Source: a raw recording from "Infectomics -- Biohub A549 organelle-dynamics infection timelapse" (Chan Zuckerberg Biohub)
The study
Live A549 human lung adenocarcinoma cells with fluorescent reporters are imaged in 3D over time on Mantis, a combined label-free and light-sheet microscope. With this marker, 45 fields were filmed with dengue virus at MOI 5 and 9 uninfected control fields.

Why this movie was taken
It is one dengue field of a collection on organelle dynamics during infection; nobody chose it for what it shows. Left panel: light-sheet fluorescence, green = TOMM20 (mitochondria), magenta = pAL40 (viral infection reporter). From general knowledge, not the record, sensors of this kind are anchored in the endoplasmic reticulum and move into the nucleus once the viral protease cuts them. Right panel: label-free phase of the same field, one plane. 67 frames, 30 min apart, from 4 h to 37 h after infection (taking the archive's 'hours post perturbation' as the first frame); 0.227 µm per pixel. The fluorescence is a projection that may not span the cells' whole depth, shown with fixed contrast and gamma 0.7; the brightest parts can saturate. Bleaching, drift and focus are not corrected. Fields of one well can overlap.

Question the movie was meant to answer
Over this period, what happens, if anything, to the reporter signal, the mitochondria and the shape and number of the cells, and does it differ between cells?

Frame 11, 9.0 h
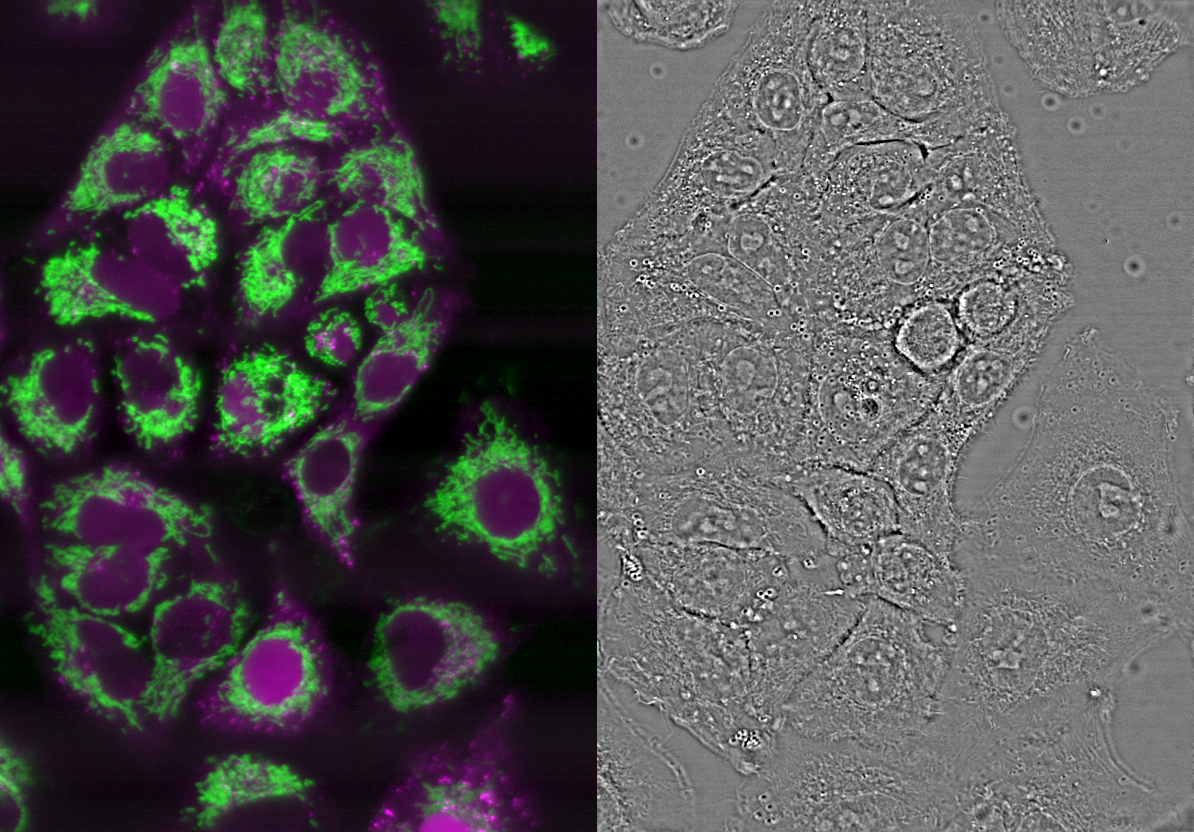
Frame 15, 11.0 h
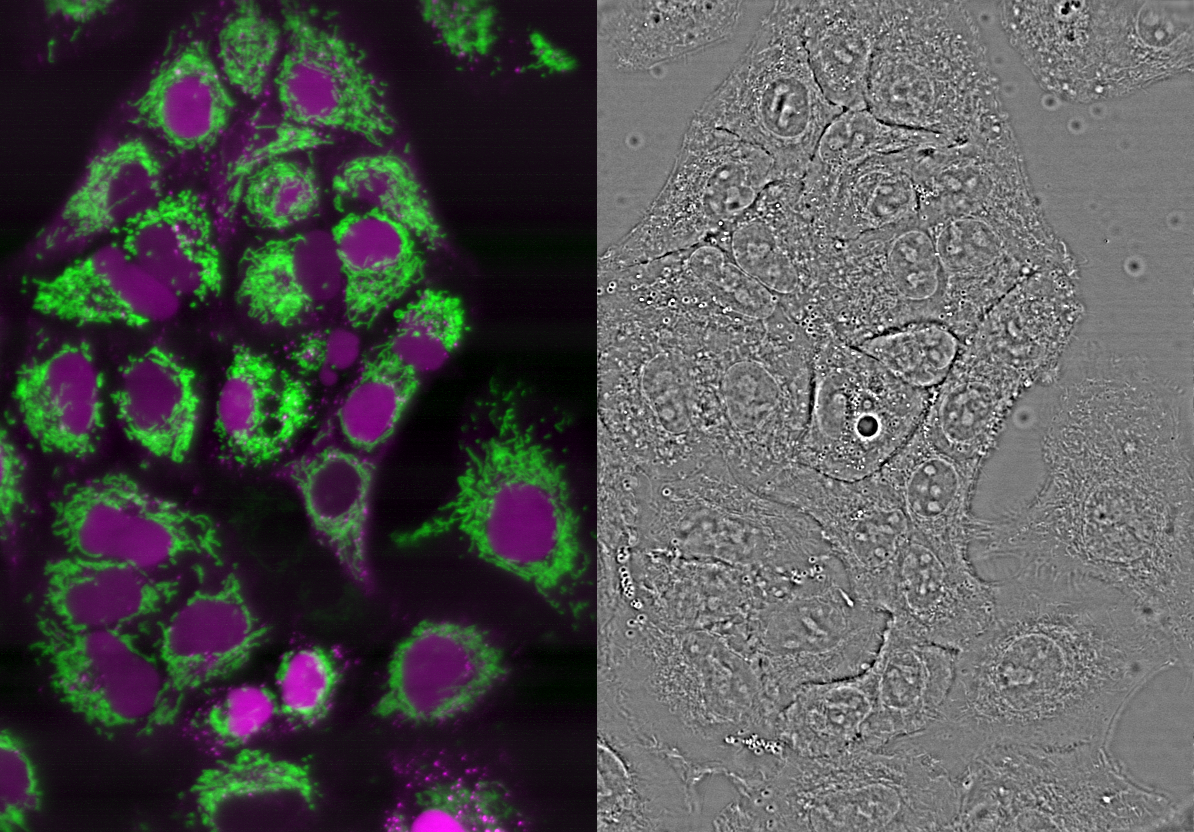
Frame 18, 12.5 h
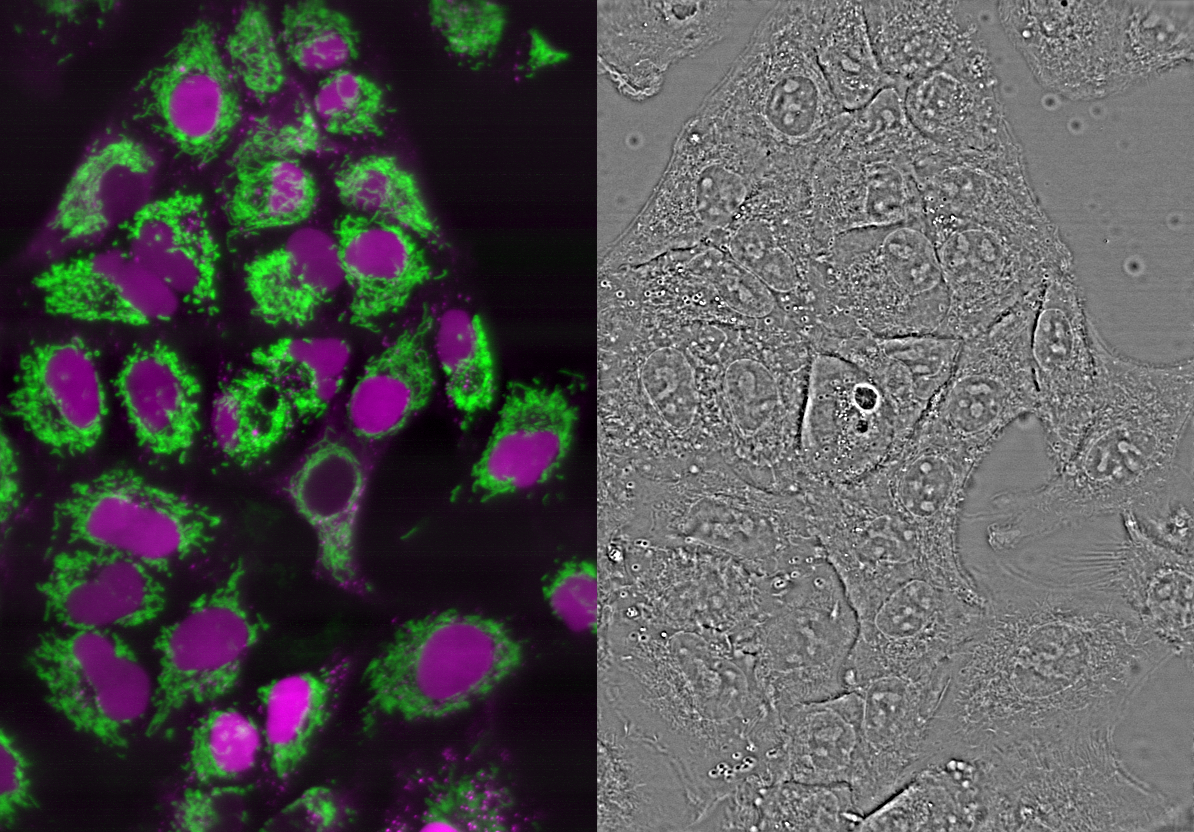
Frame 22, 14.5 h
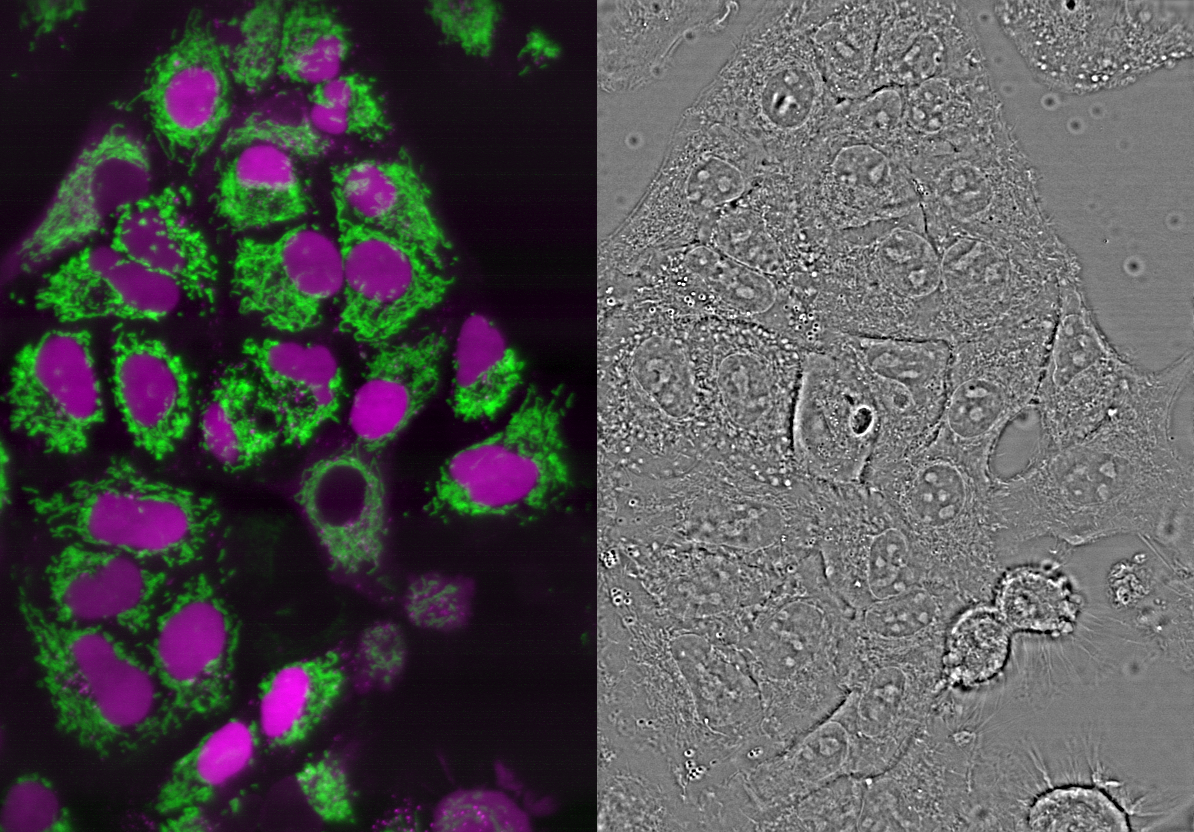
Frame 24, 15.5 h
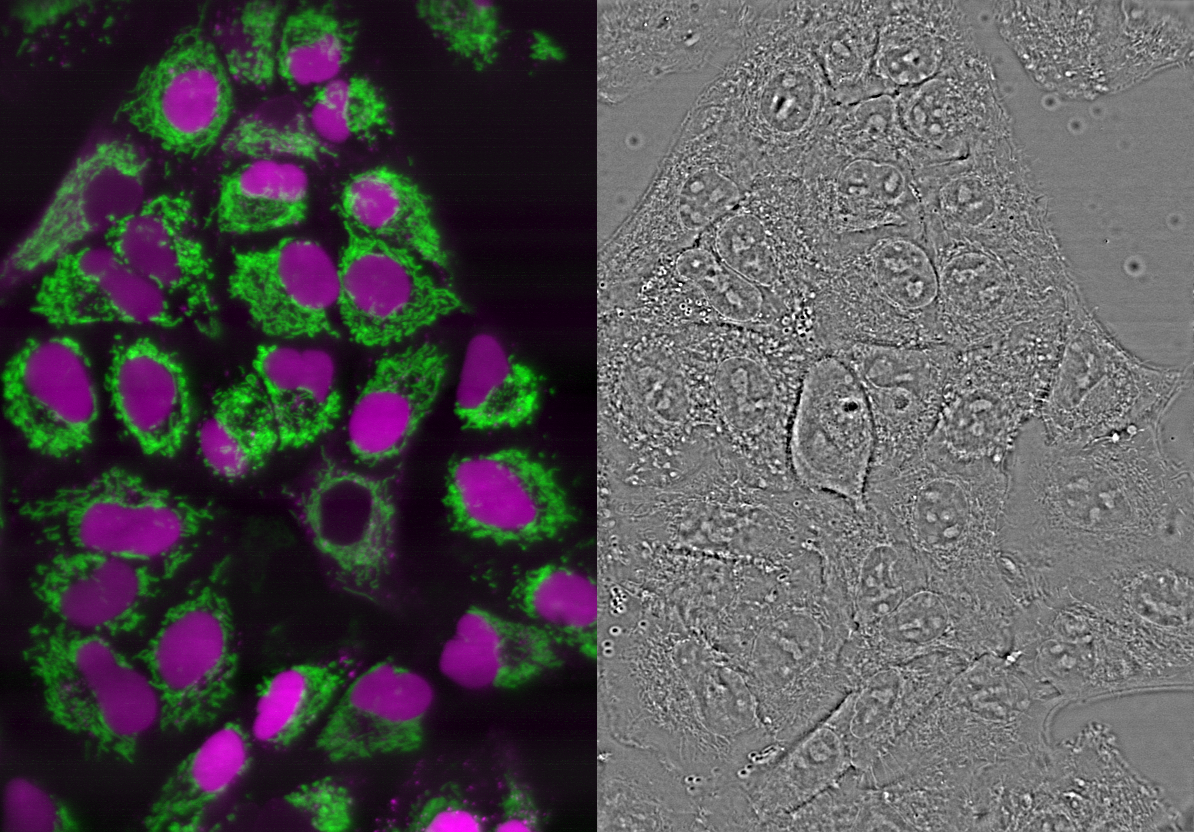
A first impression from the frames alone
Nuclear lobing runs in sister pairs. Followed by eye, the crescent-nucleus cell and the bilobed cell on the right of the island are the two daughters of the cell that divided at 8.5 to 9.0 h. The lower-right notched and multilobed nuclei are the two daughters of the 14.5 h division. Both members of both pairs deform at roughly 15 to 21 h. Cells not seen to divide, such as the spindle-shaped cell and the reporter-filled cell just above it, keep mostly smooth nuclei, as do some daughters of the 5 h divisions. This suggests an inherited or mitosis-derived cause, such as abnormal chromosome content, extra centrosomes or envelope reassembly while protease is active, and not only crowding. The daughters of the free right-hand cell stay mostly oval, so dividing after activation is not sufficient. Uninfected fields also contain lobed nuclei.

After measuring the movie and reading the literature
Sister nuclei are modestly alike in lobing
In dengue-exposed cancer cells, the two daughters of a division tend modestly to end up with similarly smooth or similarly dented nuclei, but in 3 of 20 pairs they differ, and they are not clearly more alike than unrelated neighbouring daughters.

What fails or is missing comes first. Sisters were not significantly more alike than the nearest unrelated daughter in the same frames (0.031 against 0.042, p=0.15). In this movie alone the sister correlation misses significance (ICC 0.44, p=0.06; 0.41, p=0.08 without the two index pairs). Control nuclei lack nuclear reporter and were not measured, and no lamin, centrosome, microtubule or DNA marker exists. So neither inheritance nor a viral cause is tested.

The first reader's lineages do hold, 2 of 2. In the right island one cell rounds at 8.5 h and has split by 9 h; its daughters become the crescent and the bilobed nucleus. At lower right a cell with a smooth oval nucleus divides at 14.5 h and both daughters develop notches. The degree is unequal: solidity falls to 0.76 in one lower-right daughter and to about 0.90 in the other. The crescent cell is misshapen already at 11-12 h, earlier than stated, and the bilobed cell partly recovers.

Across 12 pairs here and 8 in two other dengue wells, sisters are more alike than partners shuffled within each movie: ICC 0.48, p=0.002, and 0.52 without the index pairs. At a cut-off chosen afterwards, 9 of 20 pairs are both uneven, 8 both smooth and 3 split; in the two narrower windows 7 and 6 of 18 are split. The likeness is real in the pooled data but moderate.

Lobing goes with division in this movie: 11 of 24 daughters but 1 of 8 cells not seen to divide fall below 0.95 (p about 0.003, treating cells as independent). The three mothers measurable before division were smooth. Division is not sufficient, as many daughters stay oval, and not strictly necessary, as one undivided nucleus is notched and another indents late.

Virus is not required for a daughter to lobe. In one uninfected field a daughter of the frame-20 mitosis becomes horseshoe-shaped within 1-4 h, and a nucleus from a later division looks two-lobed. These are two nuclei judged by eye; their sisters do not clearly match, and most other control daughters stay rounded. A higher rate in infected cells remains possible.

Projection cannot produce the deep, persistent notches, but it alters mild values and could add to a weak sister correlation because sisters lie close together.

My inference is generic shaping of an off-centre nucleus after mitosis, with partly shared conditions between sisters. The nearest opened paper, PMC4350100, already ties lobed nuclei to mitotic exit in HeLa cells after YB-1 loss. What is left as new is a modest sister correlation in 20 dengue-exposed pairs. No paper accompanies the record.

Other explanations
1. Inherited defect passed to both sisters (chromosome content, extra centrosomes, weak lamina): for, pooled ICC 0.48 of 20 pairs, surviving removal of K/L and Q/R; against, 3 of 20 pairs split, unequal degree within Q/R, reversible shapes, no advantage over neighbours at p<0.05, no multipolar division noticed. Untested by any marker. Probability 0.18 as main cause.
2. Envelope reassembly while viral protease is active: for, Q/R divided after reporter entry and lobed. Against, O/P, W/X and Z1/Z2 (3 pairs) divided after entry and stay smooth; T/U divided at about 5 h, hours before visible entry, and lobed; uninfected daughters can lobe. Infection raising the rate is not excluded. Probability 0.10.
3. Crowding or shared neighbourhood: sisters are about as close as nearest non-sisters (95 against 115 px) and the sister advantage is not significant, so this is not separated from inheritance. Against crowding alone: Q notches while fairly free. Probability 0.12 as main cause.
4. Projection or segmentation: cannot create the deep notches in K, L and Q, which persist over many frames and are filled by mitochondria. It can change mild values, and because sisters lie near each other at similar depth it could add to a weak sister correlation. Probability 0.05 as main cause.
5. Viral replication membranes pressing on the nucleus: untested; 7 of 8 undivided nuclei are smooth despite reporter entry, so not sufficient.

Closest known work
Nearest opened: PMC4350100 (passages): YB-1 loss in HeLa gives lobulated nuclei in G1 from faulty envelope reassembly with stray microtubules; thymidine arrest prevents it. Same: lobing tied to mitotic exit. Different: knockdown, HeLa, no virus, no sister statistic in the passages read. Left as new: only a modest sister correlation in 20 dengue-exposed A549 pairs, not separated from neighbourhood.
PMC10754076 (opened, passages): flavivirus replication membranes converge beside the nucleus; no nuclear deformation or lineage in the passages.
PMC13517270 (opened, term search with no match): Zika replication compartment next to the nucleus.
PMC7354628 (abstract only): dengue and Zika protease and nucleoporins.
PMC6468536 (abstract only): emerin in nuclear reassembly after mitosis.
PMC12863304 (abstract only): paclitaxel deforms nuclei in interphase, so mitosis is not always needed.
PMC2222239 (abstract only): inheritance of nuclear shape in yeast, a closed mitosis.

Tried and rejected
A first ICC of 0.86 was rejected: frames before reporter entry were segmented wrongly. Values after nuclei merged (P8, R1, R5) were rejected because both tracks held one joint outline; R5 dropped, P8 and R1 cut before merging. The bright lobed pair in well A4 was not used because its division was not seen. Sister assignment of the four 5 h daughters (T/U, S/V) rests on one anaphase axis. Control solidity was not measured. A first title saying sisters share lobing 'infected or not' was withdrawn: sister likeness was never shown in controls. The folded nucleus in control other8 (frames 44-58) has no observed division and is not counted as a daughter. Brief nuclear dimming of P2b at frames 29-30 was not pursued.

